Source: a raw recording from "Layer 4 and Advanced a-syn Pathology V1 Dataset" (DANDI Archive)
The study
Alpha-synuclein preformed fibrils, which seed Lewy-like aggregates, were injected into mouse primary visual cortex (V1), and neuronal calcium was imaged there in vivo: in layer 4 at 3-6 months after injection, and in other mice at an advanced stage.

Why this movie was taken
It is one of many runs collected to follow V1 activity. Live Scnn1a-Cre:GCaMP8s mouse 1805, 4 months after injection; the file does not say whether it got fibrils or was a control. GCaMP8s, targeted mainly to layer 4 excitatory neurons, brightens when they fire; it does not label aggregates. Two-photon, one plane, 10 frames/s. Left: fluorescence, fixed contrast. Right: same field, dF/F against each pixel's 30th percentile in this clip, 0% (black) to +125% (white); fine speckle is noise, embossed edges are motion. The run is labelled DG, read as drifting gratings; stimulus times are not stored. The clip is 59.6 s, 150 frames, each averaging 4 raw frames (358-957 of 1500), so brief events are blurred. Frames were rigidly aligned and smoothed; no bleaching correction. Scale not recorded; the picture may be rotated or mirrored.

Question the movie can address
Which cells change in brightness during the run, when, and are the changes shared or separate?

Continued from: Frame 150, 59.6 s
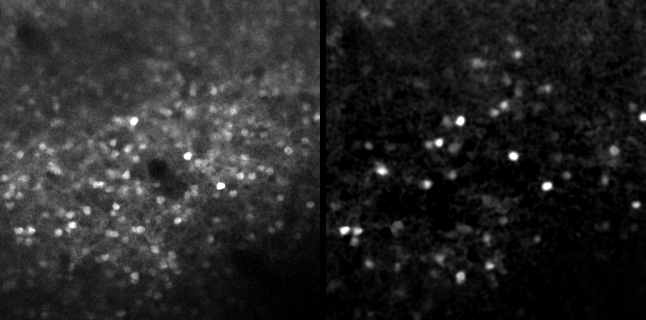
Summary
Layer 4 excitatory neurons relay thalamic visual input into V1. GCaMP8s reports the calcium that enters as they spike, and the signal fades as calcium is cleared. Over 59.6 s, small subsets fired in turn while most neurons stayed near baseline. One soma below the vessel was active from 0 s to nearly 10 s, and again near 29 and 49 s; the sheet was quiet at 12.8 s. Broader recruitment began at 17.6 s and handed over cell by cell until about 26 s. A touching pair dominated from 31.6 s and weakened by 40 s. Two neurons flanking the vessel then led from 40.8 to 45.2 s, with a wider recruitment peaking near 44 s. After a low near 49.6 s, activity moved across the vessel at 52.8 s, and a scattered group joined from 57.2 s, the broadest of the clip. The changing subsets fit common drive filtered by individual tuning and inhibition, though those mechanisms are inferred. Field-wide dimming, as at 5.6, 30 and 37.6 s, affected the whole field almost in proportion and left the tissue sharp, so it is neither lost focus nor network silencing; illumination, light collection or widespread neuropil activity could cause it. Real movement smeared the tissue at 53.6 and 54.8 s.

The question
The movie answers this partly. It clearly shows that individual somata brighten at different times: the strong cells at 0.0, 24.0, 40.4, 53.2 and 59.6 s are largely different sets. The changes are mostly separate, with some sharing. Neighbours rose together near 22.8, 31.6 and 52.8 s, and scattered cells were briefly active together at 35.6–36.0 s and from 57.2 s, but their durations usually differed. Opposite changes in adjacent cells around 24.4–25.2 s need cell-specific calcium changes. Weak events are uncertain when the overall level changes, notably at 37.6 s, and when the tissue smears, at 53.6 and 54.8 s. Without stimulus times or treatment, the movie cannot identify grating responses or an alpha-synuclein effect.

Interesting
1. Some neurons stay bright for seconds. The larger neuron beyond the vessel remains strong from 52.8 to 59.6 s. Repeated spiking is probable (moderate confidence), but slow calcium clearance could contribute. In another fibril model, layer 2/3 of somatosensory cortex showed raised spontaneous activity (PMC8643497), so cell-attached recording with imaging, compared between fibril and control mice, would be a direct test here.

2. The touching pair reactivates together at 31.6, 36.8 and about 48–51.6 s, with unequal amplitudes, but the lower cell also fires largely alone near 2–5 s and 46–47 s. Partly shared input or similar tuning is plausible (low to moderate confidence). Signal spill between the cells may add to their similarity but does not explain the solo bouts. Neuropil-corrected traces, repeated trials and paired recordings would test this.

3. Active cells are sometimes grouped, as on one side of the vessel at 53.2 s, where the haze also rises locally, and sometimes scattered, as at 59.6 s. Local thalamic input or retinotopic position could produce the grouping (low confidence). The broad final recruitment follows a burst of tissue movement, so running or arousal may drive it, and a small lasting shift of plane may add to it. Receptive-field and tuning maps, with eye and running measurements and a structural reference channel to track motion, would help distinguish these.

